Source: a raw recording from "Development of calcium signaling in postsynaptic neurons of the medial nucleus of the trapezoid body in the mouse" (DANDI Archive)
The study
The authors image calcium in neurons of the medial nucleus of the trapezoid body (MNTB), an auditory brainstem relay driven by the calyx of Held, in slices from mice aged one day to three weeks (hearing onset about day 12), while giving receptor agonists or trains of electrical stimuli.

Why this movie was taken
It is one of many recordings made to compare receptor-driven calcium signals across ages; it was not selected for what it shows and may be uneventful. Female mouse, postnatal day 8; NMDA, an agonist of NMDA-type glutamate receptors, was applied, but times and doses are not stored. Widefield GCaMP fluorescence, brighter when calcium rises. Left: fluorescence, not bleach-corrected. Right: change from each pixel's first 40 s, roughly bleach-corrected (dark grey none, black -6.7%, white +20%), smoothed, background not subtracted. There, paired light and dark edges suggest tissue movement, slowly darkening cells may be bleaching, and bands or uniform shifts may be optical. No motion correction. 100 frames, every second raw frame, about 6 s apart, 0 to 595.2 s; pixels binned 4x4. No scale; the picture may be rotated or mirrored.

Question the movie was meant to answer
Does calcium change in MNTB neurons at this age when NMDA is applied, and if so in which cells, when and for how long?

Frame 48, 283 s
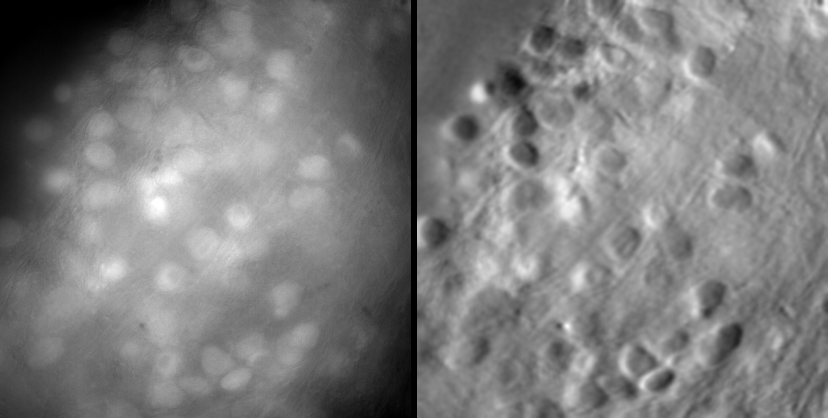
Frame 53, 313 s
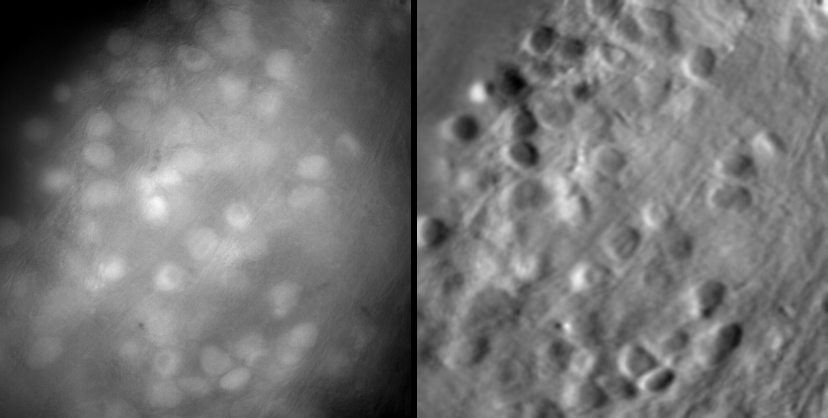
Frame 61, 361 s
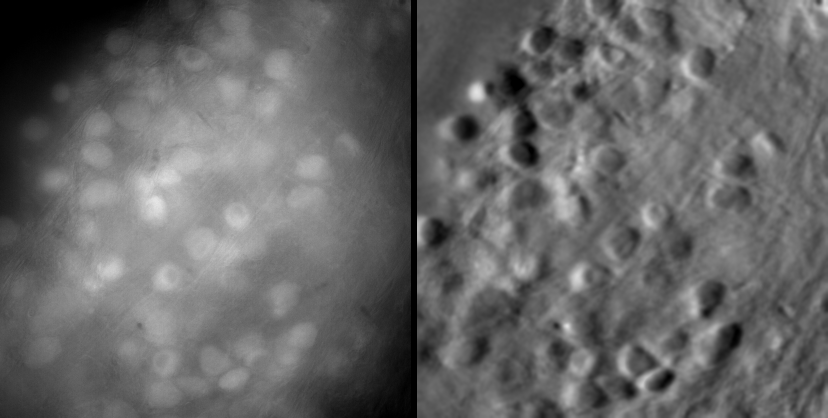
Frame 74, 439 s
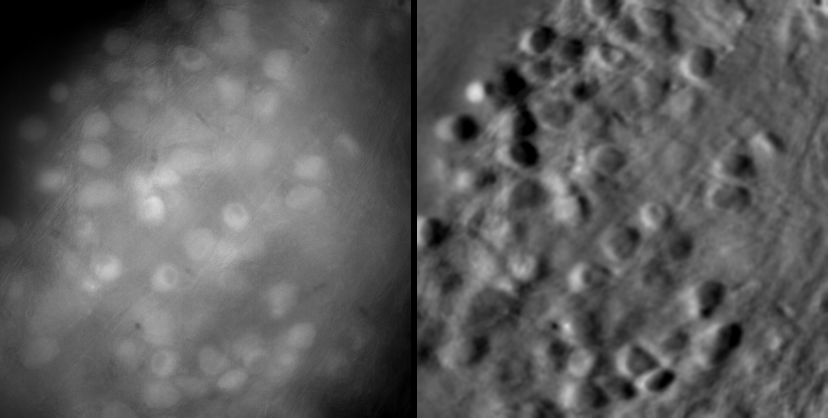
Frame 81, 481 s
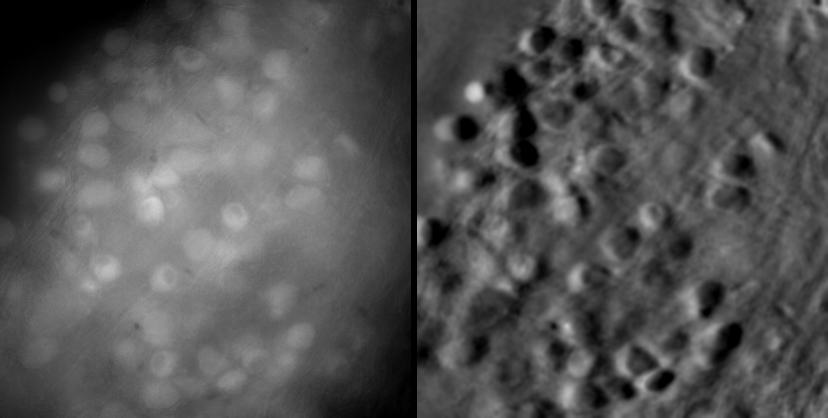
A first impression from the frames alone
One neuron makes a private calcium transient about 100 s after the first responders, while the rest of the nucleus is already recovering. Seen: the soma shows no gain of its own at 271 s, appears at 277 to 283 s, is strong by 289 s, holds to about 313 s, then falls slowly and is nearly back to its starting level by 595 s. It also emerges in the raw fluorescence as a ring round a dim centre. The early cells and the haze are falling at this time, and nearby drift edges do not jump, so a shared optical change or displacement explains it poorly. Established: direct gating by bath NMDA should roughly follow local agonist concentration. Inference: the abrupt late onset suggests a threshold event such as relief of magnesium block with voltage-gated calcium entry, store release, failing calcium extrusion, or synaptic recruitment. A deep or poorly perfused cell is the simplest alternative, but a sharply focused soma is less likely to be deep.

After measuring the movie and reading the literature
One brainstem neuron answers NMDA very late
In one young mouse auditory brainstem slice given an NMDA receptor agonist, one neuron stayed nearly silent for 80 to 94 seconds after most measured neighbours had begun to respond, then brightened steeply and recovered over several minutes; why it was late was not tested.

The cause of the late response cannot be tested here: there is no blocker, voltage record, repeat or drug time. The event itself is real. After registration, the soma below the centre of the nucleus holds an almost flat contrast until about 264 s, then doubles it by 300 s, crossing 20% of its rise at 271 s and 80% at 287 s, and falls by half 138 s after the peak. A difference image across the onset holds one strong positive object in the whole field, this cell. Shift and sharpness pass smoothly through these frames and the haze is falling, so focus, movement and stray light do not explain it. Nor does data handling: the frames are single binned exposures, without projection or averaging.

It is 1 of 29 automatically found sites, 48 s later at half-rise than the next latest. Of 16 measured responder somata, 13 reach 20% at 177-191 s, two more (F and L) at 227-228 s, and this one at 271 s. F and L, like it, lack an early step and rise steeply, so the cell is the extreme of a group of three. Not every other cell is recovering when it starts: three peak at 264-270 s.

It does not repeat. Two comparable NMDA slices show tight onsets, 48 of 48 and 36 of 36 sites with no straggler. Three further movies show none but are weak tests, because of movement, drift or lack of response.

My preferred explanation, at about 45%, is inferred: magnesium block keeps a few cells below threshold until depolarisation becomes self-reinforcing. The steep rise in 3 of 16 cells (8-16 s, against 30-70 s in the other 13) supports it. Against it, most cells respond promptly, this cell rises more slowly than F and L, the replicate slices are synchronous, and the weak bump near 200 s that might show prompt drug arrival may be haze. Late drug arrival is less likely given a focused soma and an early neighbour, but depth was not measured and F and L lie towards the sides of the field. Release from inhibition also remains; the paper's finding that glycine and GABA calcium responses are almost gone by P7 neither proves nor excludes shunting. Recovery argues against calcium deregulation.

The source paper averages 8-12 cells and reports peak and area; I found no latency analysis, and could not see the single-cell traces in its Fig. 1G. The nearest paper I opened, PMC12839610, already reports delays of about 80 s between hippocampal neurons, set by inhibition. What remains new is one example with NMDA in prehearing MNTB: worth a repeat with strychnine, AMPA-receptor block or calcium channel block, but modest.

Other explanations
1. Late synaptic recruitment or release from inhibition, including washout of co-applied glycine (in the NMDA stock). For: onset about 30 s after the haze peak. Against: no neighbour changes with it; the paper finds GABA/glycine calcium responses almost gone by P7 and suggests these transmitters may still depolarise slightly at P7-8, so inhibition would have to act by shunting; no drug times. About 20%; overlaps the threshold account.
2. Late drug arrival (deep or poorly perfused cell). For: F and L, the other late starters, lie towards the sides of the field, and depth was not measured. Against: focused soma with a clear nucleus; cell A, about 55 px away, starts at 178 s; rise of 16 s, shorter than in all 13 early cells. About 15%.
3. Store release or delayed calcium deregulation. For: abrupt and individually timed. Against: recovers to 16% within 5 minutes. About 10%.
4. Spontaneous burst unrelated to NMDA. For: drug times unknown, a single event. Against: none like it before NMDA or in the replicates. About 7%.
5. Focus, drift or optical artefact. For: focus creeps all through the movie and the nucleus sharpens. Against: smooth shift and sharpness at onset, only this soma brightens. About 3%.

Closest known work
Nearest: PMC12839610 (opened in part). Hippocampal neurons in culture and adult slices respond non-simultaneously to domoic acid, glutamate and KCl; GABAergic cells lead, others follow up to about 80 s later with domoic acid, and bicuculline removes the delay. Same: agonist-evoked delays of tens of seconds between neurons. Differs: other agonist, nucleus and age; there the majority is delayed, here one cell (with two milder cases) among presumed glycinergic MNTB neurons. What is left as new: a single example of such a delay with NMDA in prehearing MNTB; no new mechanism.
PMC9313431 (opened in part): delayed calcium deregulation in cultured cortical neurons is stochastic per cell; differs because it accompanies failure, while this cell recovers.
PMC11232372 (opened in part): in P8-12 slices GCaMP-filled neurons ignore NMDA puffs (39 of 39); bears on filled non-responders here, not on the late cell.
PMC4973988 (not opened, abstract opening only): glycinergic inhibition of MNTB in gerbil; a lead only.
PMC13679670 (source, opened): population averages.

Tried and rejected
- Focus step at onset: image sharpness and shifts smooth through frames 40-56.
- Spread across the soma: rims and nucleus rise together within about one 6 s frame; nuclear signal may be cytoplasm above or below.
- A second equally late cell in this movie: the other late-search hits above 100 units are near cell C, at the first frame searched, in cells still peaking at 250-290 s.
- Late cells in other movies: none among the hits inspected.
- AMPA response of the same cell: the AMPA movie does not look like the same field.
- Early bump as proof of prompt drug arrival: above noise, but too diffuse to rely on.
- Raw-data handling as the cause: movie uses single exposures (every second raw frame, 4x4 binned), with no projection or time averaging; dropped frames limit timing to about 6 s but cannot make a 300 s event. I used the left panel, not the bleach-corrected one, and this cell (about 10,700 units) is below the display ceiling of 12,010. Widefield light sums depth, so haze is subtracted only approximately; that affects the weak early bump, not the ring-shaped late rise.
- Not run: latency against depth or focus, full-rate recording, formal count of two-step cells.

